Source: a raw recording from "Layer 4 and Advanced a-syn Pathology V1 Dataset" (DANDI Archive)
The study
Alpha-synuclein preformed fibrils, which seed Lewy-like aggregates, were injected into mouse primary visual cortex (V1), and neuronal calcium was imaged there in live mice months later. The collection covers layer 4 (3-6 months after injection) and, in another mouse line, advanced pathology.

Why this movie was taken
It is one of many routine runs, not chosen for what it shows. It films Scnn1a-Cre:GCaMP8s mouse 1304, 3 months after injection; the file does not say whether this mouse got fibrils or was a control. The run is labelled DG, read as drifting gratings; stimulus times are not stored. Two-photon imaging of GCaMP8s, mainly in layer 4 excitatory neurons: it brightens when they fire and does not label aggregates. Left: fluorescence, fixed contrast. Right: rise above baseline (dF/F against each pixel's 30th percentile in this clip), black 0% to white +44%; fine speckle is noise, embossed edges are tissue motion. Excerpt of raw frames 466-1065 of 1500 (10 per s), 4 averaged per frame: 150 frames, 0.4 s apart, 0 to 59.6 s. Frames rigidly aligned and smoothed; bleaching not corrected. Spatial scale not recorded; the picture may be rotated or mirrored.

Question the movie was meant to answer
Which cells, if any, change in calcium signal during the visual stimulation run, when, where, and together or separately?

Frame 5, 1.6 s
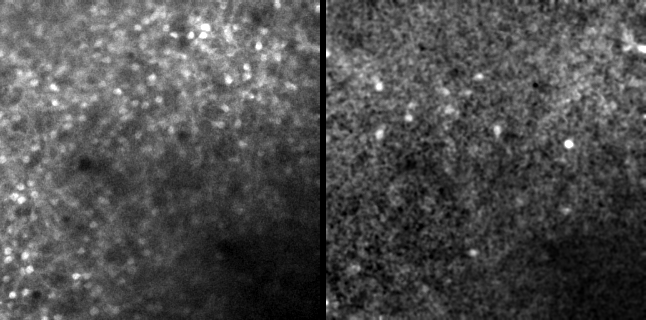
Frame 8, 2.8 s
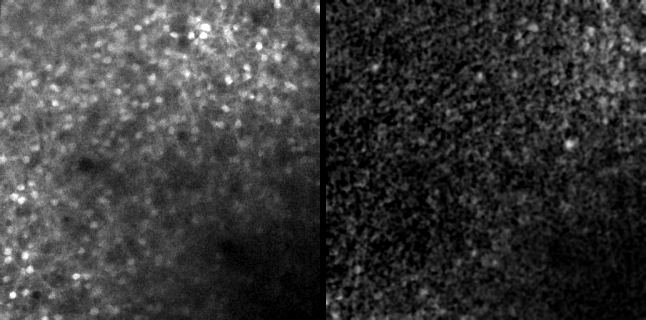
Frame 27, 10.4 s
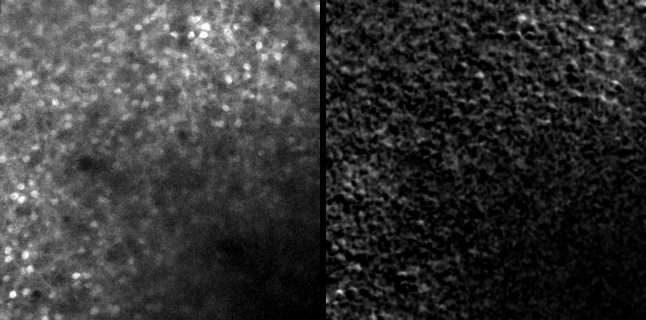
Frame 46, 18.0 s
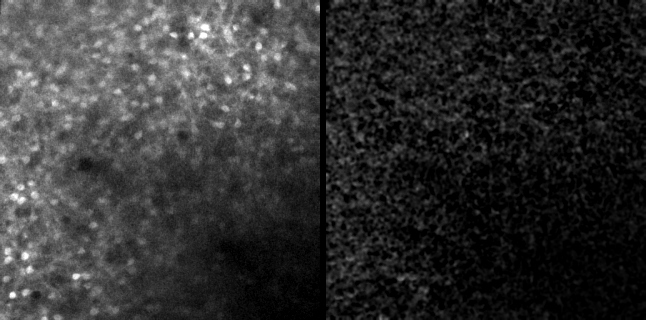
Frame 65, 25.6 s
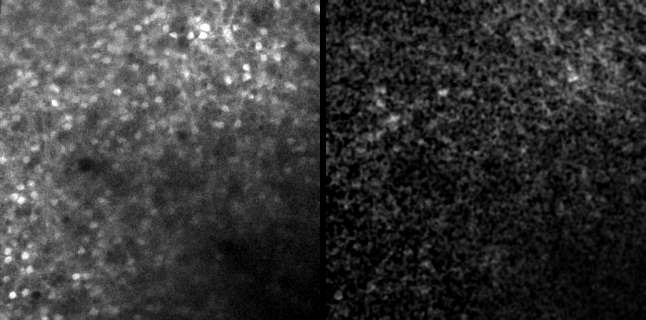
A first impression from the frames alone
A distributed set of neurons seems to re-form at about 1.6, 22.0 and 52.4-53.6 s. The frames show the opening-pair upper cell, the midway neuron and the dense-patch edge signal active together at 1.6, 22.0 and 52.4-53.6 s. The border neuron joins at the first and last times. At 29.2, 40.4, 45.6 and 49.2 s other cells dominate. The notes describe these cells singly and never link them. In mouse V1, cells with similar tuning are intermixed, so the same grating could recall the same scattered set. The gaps are close to whole numbers of four-second cycles, which would fit a repeated stimulus; a recurring spontaneous assembly is the alternative. I matched the sites by eye, and the tissue is displaced at 22.0 s.

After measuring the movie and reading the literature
Same scattered spots brighten at three moments
Three of four chosen spots in mouse visual cortex brighten near 2, 22 and 53 seconds, but at least one other moment matches as well and the wider population does not detectably repeat its pattern, so no special re-forming network is shown.

The reader proposed that one distributed set of layer 4 neurons in mouse V1 re-forms at about 1.6, 22.0 and 52.4-53.6 s. The decisive comparison, with a stimulus log over all 1500 frames, cannot be run: no times are stored and this excerpt holds about 15 cycles. The main test that could be run, whether the rest of the population repeats, came out against the claim.

The basic sighting holds. Three of four sites rise in all three windows, by about 0.2-0.3 dF/F, and the fourth in two. Registered averages show them even at 22 s, so tissue displacement does not invent them. One site, the field-edge signal, is a branched structure rather than a clear soma.

The three times are not special as a set. The trio of upper cell, midway neuron and edge signal is jointly strongest near 21.6, 29.6 and 1.7 s, not 53.5 s. The border neuron responds more near 45 and 49 s than at 53.5 s, and the midway neuron exceeds 2 SD in 8 of 15 cycles.

Mean fluorescence carries a rhythm of about 4 s, found in all 5 grating runs and not in the single spontaneous run, though it is not dominant in three of the five. It is probably the stimulus, by inference. Any response locked to it recurs at whole-cycle gaps, so the spacing does not show that one grating returned.

Away from the named sites, the three cycles rank 52 of 455 triples in ROI similarity and 172 of 455 in pixels. Injected recurrences were found with 5 ROIs at 25% dF/F and 20 ROIs at 15%, but usually missed with 5 ROIs at 15%. A broad set is therefore unlikely; a small one is open.

Evidence points the other way too. The trio's co-activation exceeds time-shifted data (p=0.009, uncorrected for choosing the sites), yet 4.1% of random responsive ROI triples match it. Upper and edge stay correlated outside the events (0.31). The first and last cycles share 5 ROIs against 1.9 expected (p=0.019), and pairs sharing three cycles are in slight excess (79 against 61, p=0.035), as they also are in the spontaneous run.

Layer 4 cells respond widely to gratings, and similarly tuned cells are scattered in mouse V1. The nearest known work describes recurring V1 ensembles with far more repeats; nothing new is established here. I favour overlapping ordinary responses, with a small shared-tuning group the main rival. Cause, tuning, coupling and any alpha-synuclein effect are untested.

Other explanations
(a) The same or similar grating at the three times, recruiting a small shared-tuning group (upper, midway, edge process, perhaps the cell at 118,90): about 27%. For: 4 s rhythm, trio co-activation above shifts (p=0.009 uncorrected), residual upper-edge correlation, limited sensitivity to about 5 weak cells. Against: held-out population does not repeat, 29.6 s beats 53.5 s for the trio, border cell absent at 22 s.

(b) Recurrent spontaneous assembly: about 3%. For: excess shared-cycle pairs also occur in the spontaneous run (p=0.04). Against: events fall on the rhythm that run lacks; 3 recurrences of 3 sites cannot define an assembly.

(c) Arousal or brain-state gain alone: about 6%. For: random ROI triples match the trio about ten times more often than shifted ones (4.1% vs 0.41%), so cells co-fluctuate broadly; locomotion and pupil are not recorded. Against: pair correlations stay high after removing the common signal.

(d) Motion or edge-fill artefact for the whole set: about 2%. For: embossing at 22.0 s; the edge signal is 4 px from the border. Against: sites persist after registration, and the edge structure brightens in raw fluorescence.

(e) Alpha-synuclein effect: cannot be judged; injection status not stored.

COULD PROCESSING MAKE IT? Averaging 4 frames (0.4 s) could make sequential responses look simultaneous. A single plane cannot tell the edge process's parent cell. The 60 s excerpt leaves only 3 events among about 15 cycles. None of these would create the brightenings themselves.

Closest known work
Nearest: PMC8376248 (opened at passages): repeated coactive ensembles in V1 layer 2/3, spontaneous and with 50 repeats of one grating, tested against circular-shift surrogates. Same: scattered V1 neurons repeatedly coactive. Differs: layer 2/3, known stimulus times, many repeats, no fibrils. Left as new here: nothing established.
PMC7092962 (opened at passages): about 90% of layer 4 neurons respond to gratings, with broader tuning than in layer 2.
PMC5078743 (opened at passages): salt-and-pepper tuning with weak clustering, so scattered similarly tuned cells are expected.
PMC8643497 (opened at passages): striatal fibrils raised whisking-associated correlations in S1 layer 2/3; different area and layer.
PMC11015011 (not opened; abstract opening seen): stimulus ensembles including inactivated cells.

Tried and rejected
- First cycle matrix without a trough baseline: 0-13 similarity 0.48/0.46/0.33 (all active, held-out active, all held-out). Set aside as drift and detrending edge effects; it fell to -0.027 (ROIs) and -0.072 (pixels) with trough subtraction.
- Circular-shift p=0.008 for 9 of 15 pairs among six hand-picked sites is the test's floor, and the sites were chosen after viewing; ordinary ROI pairs have median correlation 0.28 before common-signal removal.
- Adjacent-cycle similarity: shared trough frames (inference).
- Triple-recurrence counts against a rate-preserving shuffle: p=0.05 at 2.5 SD, 0.11 at 3 SD, borderline.
- My earlier control at 25% dF/F overstated sensitivity; weaker injections were added.
- Matching cells in this mouse's other movies failed.

